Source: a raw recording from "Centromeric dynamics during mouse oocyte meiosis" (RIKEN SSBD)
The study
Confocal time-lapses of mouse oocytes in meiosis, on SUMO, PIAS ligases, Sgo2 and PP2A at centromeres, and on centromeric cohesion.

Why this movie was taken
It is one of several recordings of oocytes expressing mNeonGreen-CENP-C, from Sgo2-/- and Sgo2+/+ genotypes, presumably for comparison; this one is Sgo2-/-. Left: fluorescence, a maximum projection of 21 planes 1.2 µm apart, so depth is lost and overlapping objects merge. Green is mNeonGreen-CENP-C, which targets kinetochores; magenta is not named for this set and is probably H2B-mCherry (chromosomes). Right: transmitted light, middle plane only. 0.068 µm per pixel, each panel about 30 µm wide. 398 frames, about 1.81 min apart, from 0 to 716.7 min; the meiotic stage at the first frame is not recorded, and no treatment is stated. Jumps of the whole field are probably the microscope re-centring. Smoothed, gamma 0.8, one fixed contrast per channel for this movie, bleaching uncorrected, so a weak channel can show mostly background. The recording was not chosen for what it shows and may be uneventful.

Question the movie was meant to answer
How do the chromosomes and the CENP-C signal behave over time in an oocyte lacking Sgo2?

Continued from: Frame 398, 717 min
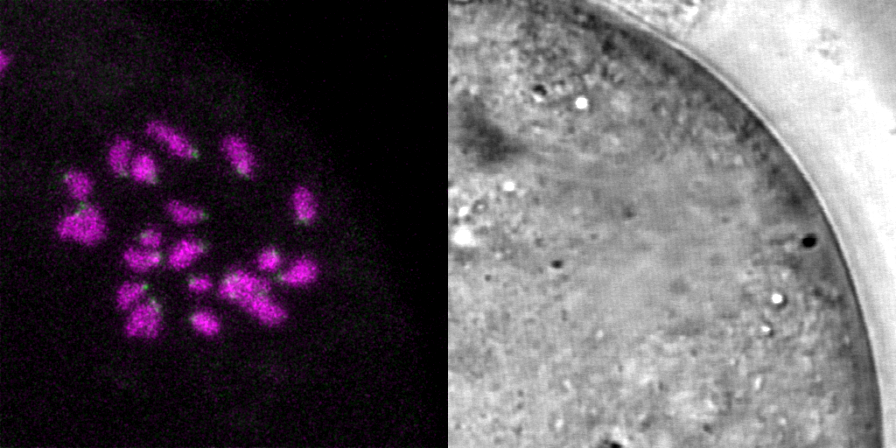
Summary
In meiosis I, kinetochores pull homologues toward opposite poles while arm cohesion resists. Sgo2 with PP2A normally protects centromeric cohesion so that sisters remain paired for meiosis II. Here, without Sgo2, most bivalents congressed and came under tension by about 60–90 min, while one left the plate at 25–27 min and reached a spindle end by 31 min. Anaphase I began at about 168 min with CENP-C spots leading, so homologues could still be pulled apart. The retained set packed together through about 217 min, loosened by 236 min without forming a nucleus, and scattered by 307 min. A large polar body formed, swelled, and probably lysed at 435–437 min. For the remaining hours, whenever enough of them were in view, the oocyte's condensed chromosomes kept rearranging without forming a stable plate. Many were short rods with CENP-C at one end, probably single chromatids that could not biorient without a sister. No second polar body was seen by 717 min.

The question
The movie answers this partly. It shows near-complete alignment (90 min), anaphase I (168–177 min), then scattered chromosomes without a stable metaphase II plate (307, 473, 502–717 min). CENP-C moves from opposite tips of bivalents (0–90 min) to the poleward edge of the retained set (191 min), then to single ends of many rods (397, 717 min). At least 25 bodies at 502 min favour separated sisters, as reported for Sgo2 loss (PMC3816256), but about 20 at 717 min do not settle it. No sister pair was seen to part, and the timing of cohesion loss is hidden by packing and projection. A second Sgo2-/- oocyte of the same session repeats anaphase I, scattering and the absence of an evident plate, while a third stays in meiosis I. The longest wild-type recording ends before anaphase, so the missing plate has no matched control and cause cannot be assigned to Sgo2 here.

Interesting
1. CENP-C-channel signal spreads over chromatin from about 177 min, peaks near 217 min at about four times its metaphase level, and is gone by about 260 min. H2B brightens only about 1.3-fold over its late-metaphase level, so compaction or simple bleed-through explains little of it, and a second Sgo2-/- oocyte does the same after anaphase. In other cells Cdk1 phosphorylation helps CENP-C bind CENP-A nucleosomes (PMC8942963), so falling Cdk1 activity might release it onto chromatin. The change is clear, its cause uncertain, and no wild-type anaphase was available. Test with single-label controls, wild-type oocytes and Cdk1 inhibition.

2. Separate rods mostly face inward with their CENP-C ends: about 85–90% from 500 to 661 min and about 75% at the end. Single chromatids may bind spindle microtubules while chromokinesins push their arms outward. Confidence is good for the orientation, low for the mechanism. Test with labelled microtubules, three-dimensional tracking and Kid (Kif22) depletion.

3. The polar body is unusually large, about 30 µm, its two chromatin groups merge by 338 min, and it later swells and probably lyses. In other work, slow spindle movement after anaphase onset lets the furrow cut deep inside the oocyte and enlarges polar bodies (PMC7341875); here a boundary formed across the midzone within about 12 min of anaphase. Size is clear, lysis likely, the link to Sgo2 unknown. Test by measuring spindle movement and polar body size in both genotypes, with a membrane-integrity dye.

